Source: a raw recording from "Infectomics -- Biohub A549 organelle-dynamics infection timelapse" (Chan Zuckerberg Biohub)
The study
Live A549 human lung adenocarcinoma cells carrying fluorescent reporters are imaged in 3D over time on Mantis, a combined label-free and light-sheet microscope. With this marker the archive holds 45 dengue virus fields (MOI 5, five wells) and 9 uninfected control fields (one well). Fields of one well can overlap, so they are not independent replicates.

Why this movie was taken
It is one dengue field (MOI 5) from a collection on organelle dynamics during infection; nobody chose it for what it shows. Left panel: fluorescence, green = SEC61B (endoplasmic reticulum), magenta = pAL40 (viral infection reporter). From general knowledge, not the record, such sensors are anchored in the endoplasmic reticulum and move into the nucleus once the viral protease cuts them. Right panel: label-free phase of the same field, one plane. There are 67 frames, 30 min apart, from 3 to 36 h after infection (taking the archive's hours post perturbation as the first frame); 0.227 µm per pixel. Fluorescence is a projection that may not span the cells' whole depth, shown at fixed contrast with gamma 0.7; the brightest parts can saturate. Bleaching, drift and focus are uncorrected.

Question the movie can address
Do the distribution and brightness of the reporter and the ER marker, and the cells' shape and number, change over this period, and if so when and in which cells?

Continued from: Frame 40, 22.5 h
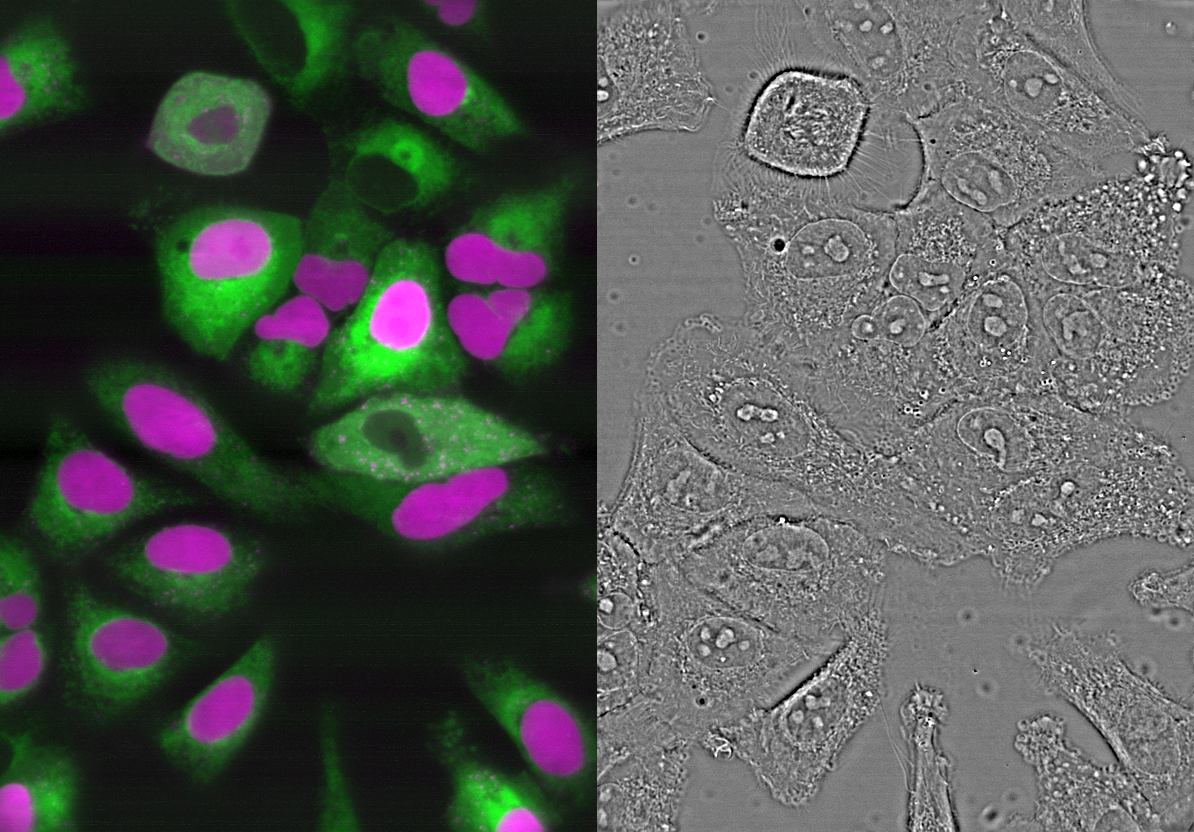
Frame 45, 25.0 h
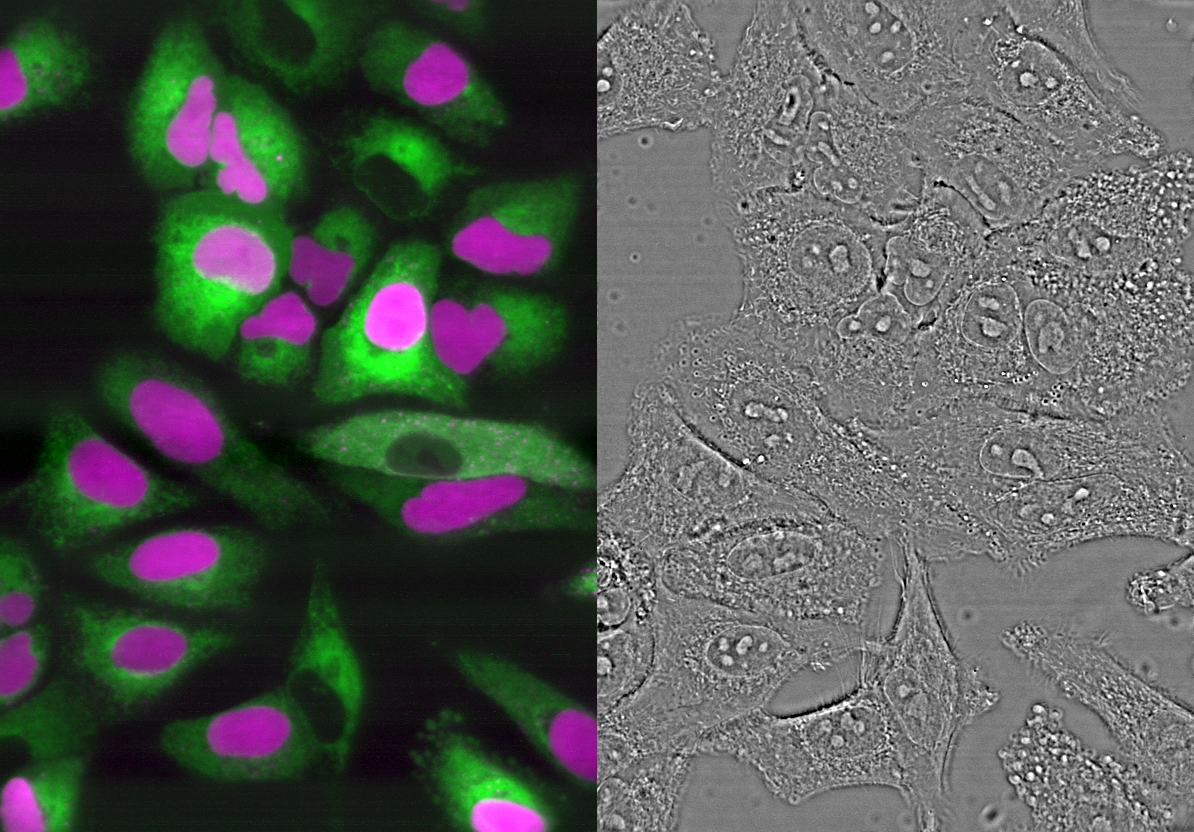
The upper sister completes division despite detectable protease activity. By 23 h it has two daughters, and pAL40 is already concentrated in both nuclei while SEC61B dominates the cytoplasm again. Such fast recovery, within 30 min of the mitotic cell holding pAL40 throughout its cytoplasm, supports re-import of cleaved reporter and does not require new cleavage. As the daughters spread, their nuclei press together by 23.5 h, then become elongated and lobed, probably through crowding and cytoskeletal or centrosomal forces.

The bright pair's unactivated member elongates but still keeps pAL40 out of its nucleus, so any protease there remains below detection; its activated partner keeps the juxtanuclear SEC61B patch. The narrow SEC61B-only cell apparently re-enters and spreads against a neighbour by 25 h, so its earlier exit was temporary.

At the lower-right edge, a reporter-positive cell has rounded, SEC61B-containing protrusions at its margin, clearest at 25 h. These may be blebs from stress or retraction, but it remains attached, and no cell visibly dies.

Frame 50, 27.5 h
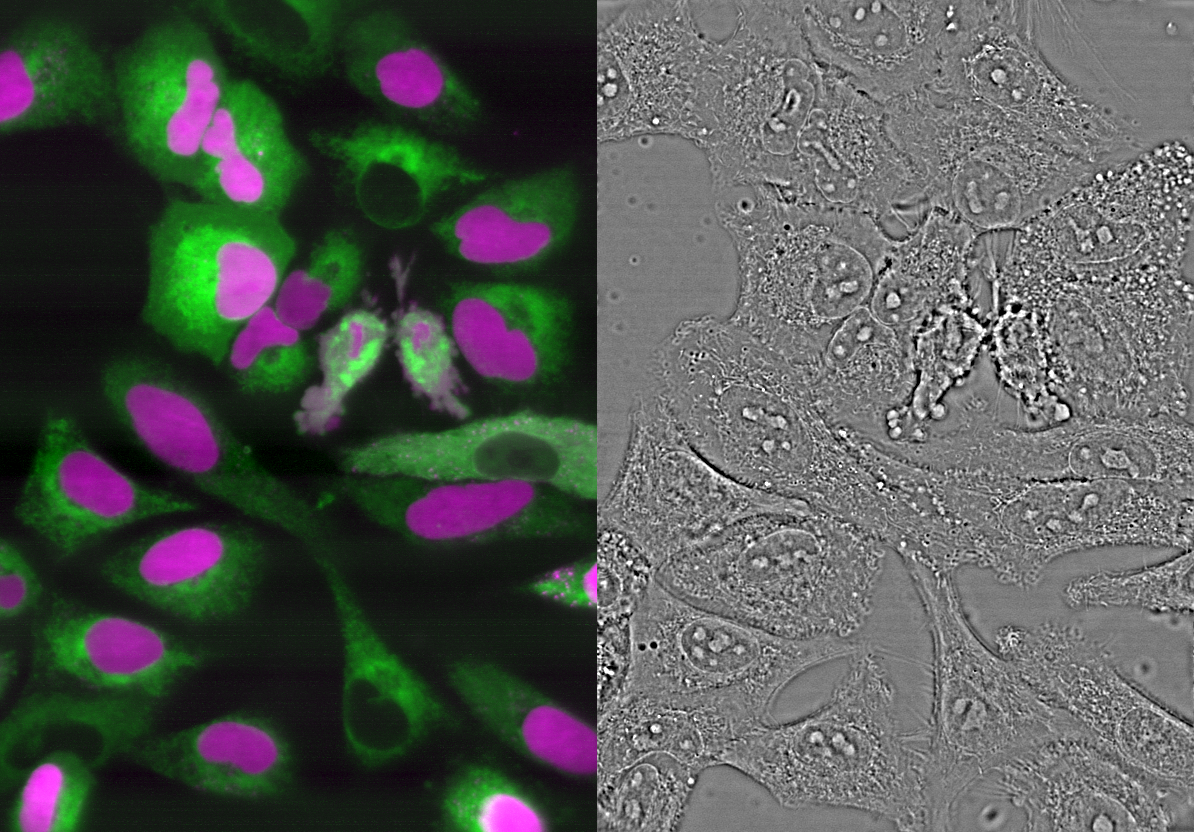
The bright pair's activated member enters and completes nuclear division, so even the most intense protease-reporter signal and a lasting juxtanuclear SEC61B patch have not blocked mitosis. At 26.5 h its nucleus is still filled with pAL40. By 27 h the reporter pervades the cytoplasm, the cell has contracted and SEC61B rings a patchy central zone, consistent with nuclear envelope breakdown. The patch has been redistributed into this ring. By 27.5 h there are two bodies on retraction fibres, each with a small central pAL40 concentration, perhaps the start of re-import into re-forming nuclei. Their ragged, blebbing margins could be late-cytokinesis cortical activity, but dying daughters would look similar; respreading would separate these.

The blebbed lower-right cell smooths and respreads by 26 h with its nucleus intact, which favours transient retraction over progressive damage. The pair's unactivated member still excludes pAL40 from its nucleus. The narrow SEC61B-only cell stretches a long process toward its neighbours, so it remains motile.

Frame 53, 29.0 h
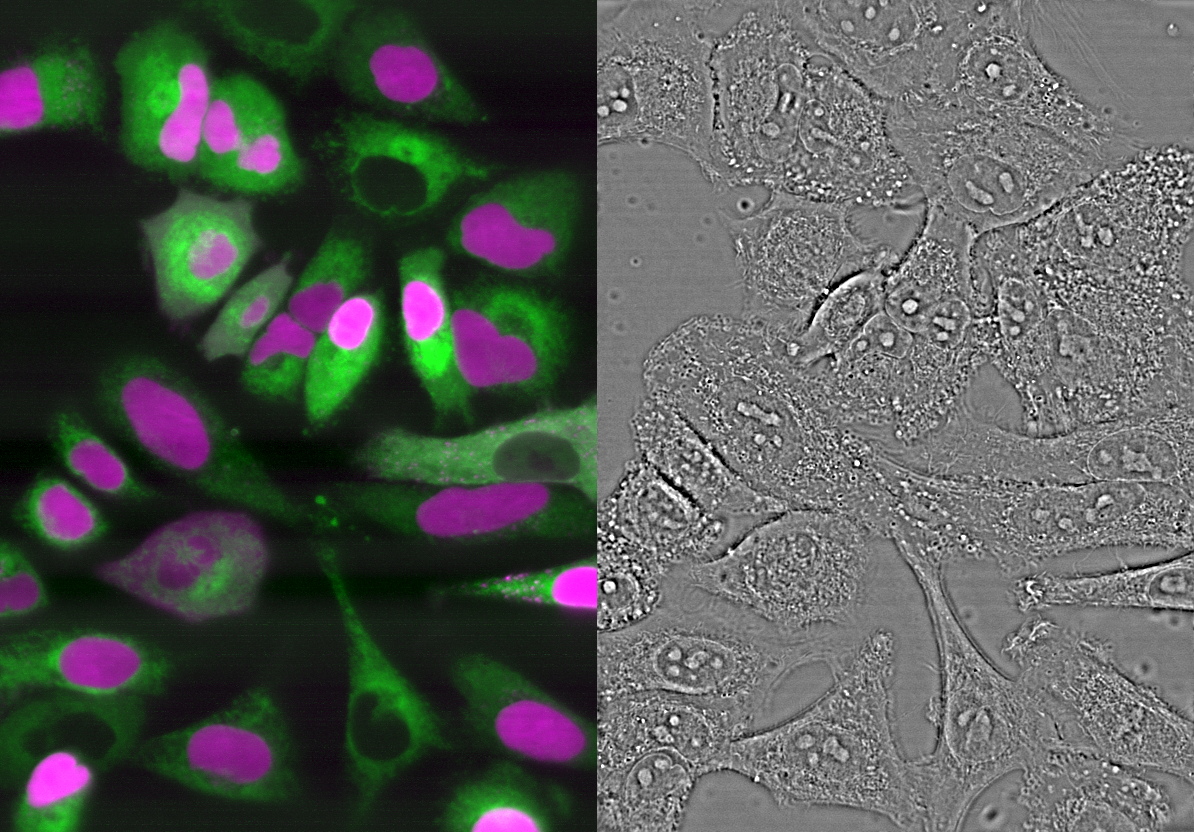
Reporter-positive cells are still cycling, with one division resolving, two more completing and a fourth beginning. The bright pair's dividing member produced viable daughters: by 28 h both have spread and their nuclei are filled with pAL40, so the ragged margins at 27.5 h were late-cytokinesis blebbing rather than death. SEC61B again gathers beside the nucleus in one daughter by 28.5 h, perhaps because the juxtanuclear ER organisation re-forms, or because the narrow cell is thick there.

The leftmost cell rounds by 28 h, has two daughters by 28.5 h and has largely refilled their nuclei by 29 h. Below them its own sister, the late-activating pale cell, loses its nuclear pAL40 by 29 h, probably in prometaphase. These sisters were born by 7.5 h from one of the rounded cells, so they re-enter mitosis about 20.5 and 21.5 h later, close to usual A549 doubling; activation during that cycle has not obviously slowed them. The lower pAL40-rich sister disperses its reporter at 28.5 h around an off-centre, probably chromosome-filled zone, then yields apparently unequal daughters, perhaps because its spindle was displaced. It was born before 3 h, so its cycle exceeded 25 h, against at least 19.5 h for the upper sister; two cells cannot show whether infection caused that difference.

The bright pair's other member remains unactivated.

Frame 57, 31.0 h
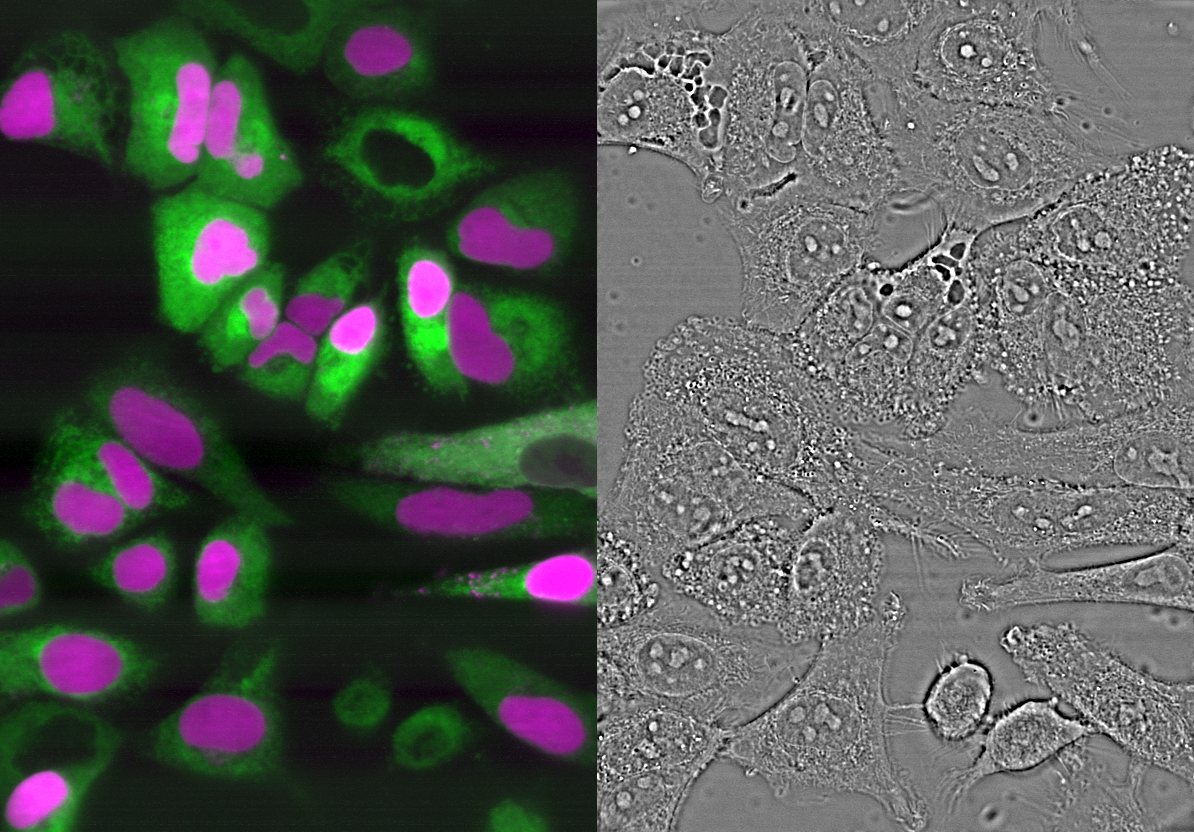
Large vacuole-like spaces have opened in two reporter-positive cells, the first clear structural change here beyond division and spreading. At the upper-left margin and beside the unequal daughters, they are distinct by 30 h, and SEC61B forms a honeycomb around them. They may be dilated ER or swollen endosomes or macropinosomes displacing it; gaps in the thin cell margin are also possible. Both cells stay attached with intact, pAL40-filled nuclei, so death is not established, nor is a viral cause.

Division continues. The probable prometaphase cell is confirmed as mitotic: it furrows at 29.5 h and has two reporter-filled nuclei by 30 h. The lower sister's unequal daughters refill their nuclei by 29.5 h, the larger far more intensely, probably because it inherited more reporter; both nuclei are irregular by 31 h. The motile SEC61B-only cell retracts its process at 30.5 h and becomes two compact bodies by 31 h, probably daughters. The bright pair's other member still excludes pAL40 from its nucleus.

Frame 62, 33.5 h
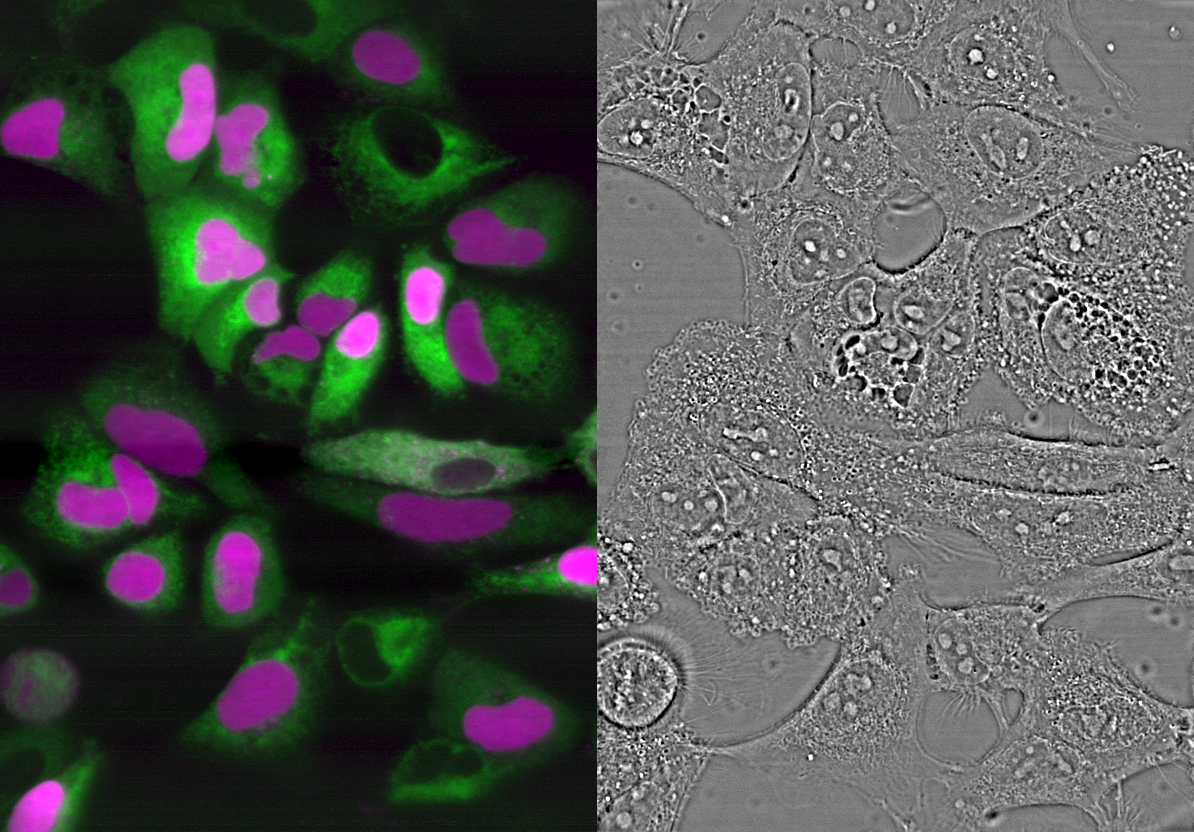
The bright pair's unactivated member divides, giving a useful internal comparison. It contracts by 33 h with its nuclear outline lost; by 33.5 h one daughter has an intact nucleus that still excludes pAL40, and the other probably lies at the field edge. Mitosis alone therefore does not load intact sensor into nuclei, which strengthens the view that activated daughters re-import reporter already cleaved. This lineage remains uninfected or below detection.

Vacuolation now looks dynamic. The first spaces beside the clustered daughters shrink by 33 h while others open in an adjacent cell, and from 32.5 h many smaller ones fill the large cell beside the narrow, intense nucleus, where its own nucleus is squeezed into a crescent. Shifting macropinosomes or endosomes could explain this, though dilated ER remains possible.

Both SEC61B-only daughters spread; one regains a SEC61B-lined nucleus and juxtanuclear patch. At lower left, a reporter-positive cell rounds and disperses pAL40 by 33.5 h, probably in mitosis.

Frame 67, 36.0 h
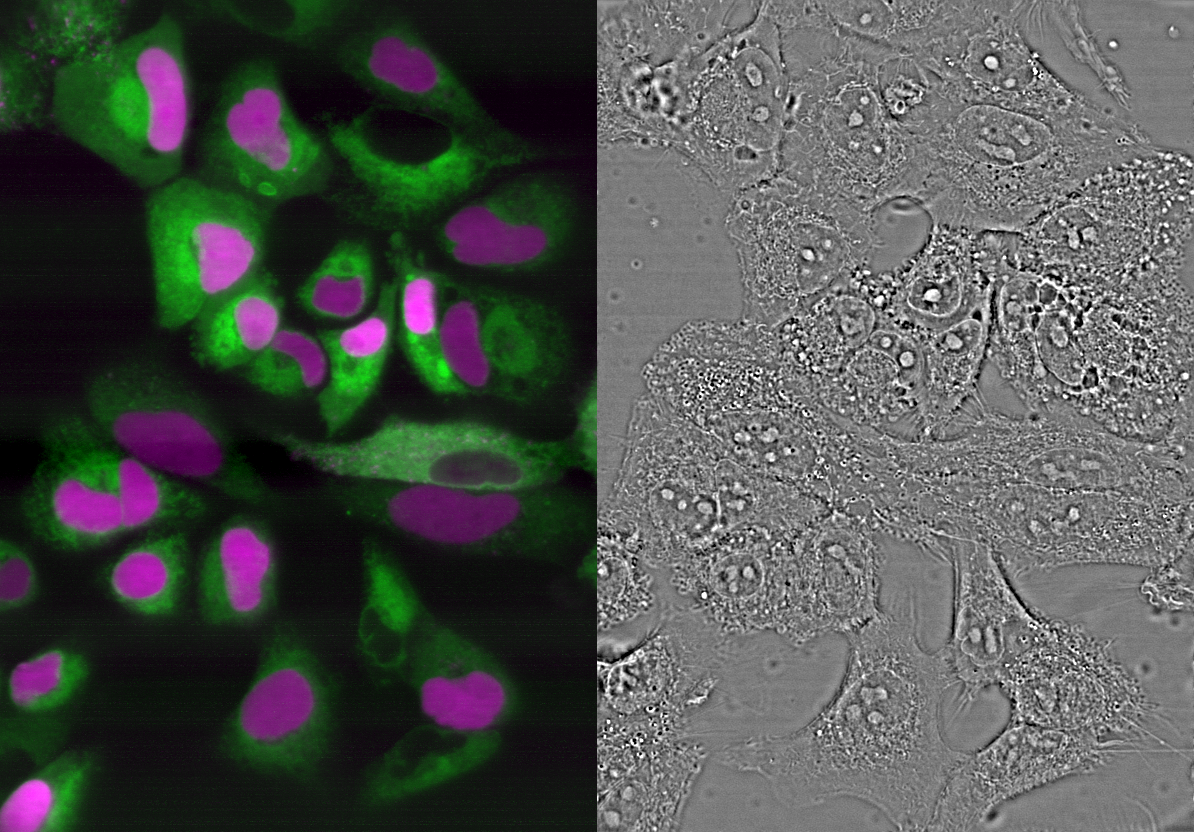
The first clear cell death occurs here: the vacuolated, reporter-positive cell at the upper-left margin collapses between 33.5 and 34 h into a refractile, blebbed remnant. Its nuclear pAL40 disappears within that same half hour, suggesting membrane rupture and leakage of soluble reporter, although one frame interval cannot separate primary lysis from apoptosis followed by rupture. Infection is a reasonable suspect, because matching vacuoles and collapse appear in infected fields of other wells but not in three fields of the single uninfected well.

Vacuoles alone do not commit cells to death. The adjacent cell spreads into the vacated space and fills with them by 34.5 h, yet has lost most by 36 h with its nucleus intact; those in the clustered daughters also shrink. Such turnover would suit endosomes or macropinosomes, but ER-derived vacuoles are described in Zika infection [PMC6971992], so their origin stays open.

The intensely activated right-edge cell retracts to the field edge by 35.5 h, leaving fibres, and only a blebbed margin is visible by 36 h; mitosis, migration or death could do this. The lower-left cell holds dispersed pAL40 from 33 to 35 h, longer than the other divisions, before one reporter-filled daughter appears by 35.5 h. In the unactivated daughter, nuclear pAL40 rises from about half to three quarters of the cytoplasmic level, mainly because the cytoplasm dims; this may be thinning or very slow activation.

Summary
Dengue virus makes its polyprotein at the ER of these A549 cells. If pAL40 works like a published sensor [PMC9640912], the viral protease frees it from the ER and nuclear pores import it, so nuclear pAL40 reports protease activity in each cell. At 3 h pAL40 lay mainly in the cytoplasm. From about 8.5–11 h it filled nuclei in several cells, first in two sisters born at 6.5 h, while their cytoplasm shifted toward SEC61B; others followed, including the upper pAL40-rich sister at 16–20.5 h. By 22.5 h most cells expressing it had nuclear signal. Three uninfected fields showed no such filling through 36 h. Activated cells kept dividing: mitosis dispersed the reporter and daughters usually regained it within about an hour, probably by re-importing cleaved product. One lineage kept its nuclei dimmer than cytoplasm even after dividing at 33–33.5 h, so it was uninfected, delayed or below detection. Vacuole-like spaces were distinct by 30 h and often reversed. One vacuolated cell died between 33.5 and 34 h; another cell retracted to the field edge by 35.5 h, fate unknown.

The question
The movie answers it partly. The reporter's redistribution is clear: cytoplasmic at 3 h, nuclear in many cells by 14 h and most pAL40-expressing cells by 22.5 h, with one lineage still not clearly activated at 36 h. The uninfected fields support a viral cause for this. SEC61B shows no uniform change; juxtanuclear patches, mitotic rings and displacement around vacuoles come and go in individual cells. Brightness is only suggestive because thickness, saturation and bleaching confound it; the elongated nucleus, among the first to fill, fades to about a quarter of its 17.5 h level by 36 h while other nuclei stay bright. Cells spread, round and divide, and the group grows denser from 3 to 22.5 h, but migration across the field edge prevents a true count. Vacuoles and collapsed cells recur in infected fields of other wells and were not evident in the three uninfected fields checked, which favours infection as their cause; those fields come from a single well, so this is not proof. SEC61B-only cells cannot report infection.

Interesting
1. Activated cells divide, and two sisters born by 7.5 h re-entered mitosis about 21 h later. Protease activity may be compatible with proliferation, leaving inherited reporter as a record of past cleavage. I am confident about division, less about inheritance. Adding a protease inhibitor after activation, with an uncleavable sensor as control, would test it.

2. The bright pair responded oppositely: one member activated from about 10 h, while the other stayed negative through division despite ample reporter, with only a slight late shift in its daughter. It may have escaped infection or restricted replication. The contrast is firm, the cause unknown. Staining for NS3 and double-stranded RNA after imaging, then tracing the cells back, would separate these.

3. Vacuoles enlarged and shrank in surviving cells after 30 h. Reversal is fairly clear and association with infection likely, but identity is open: endosomes or macropinosomes would suit the turnover, whereas Zika infection is reported to make ER-derived vacuoles [PMC6971992]. Fluid-phase dextran, LAMP1 and ER-lumen markers in matched infected and uninfected cells would identify them.

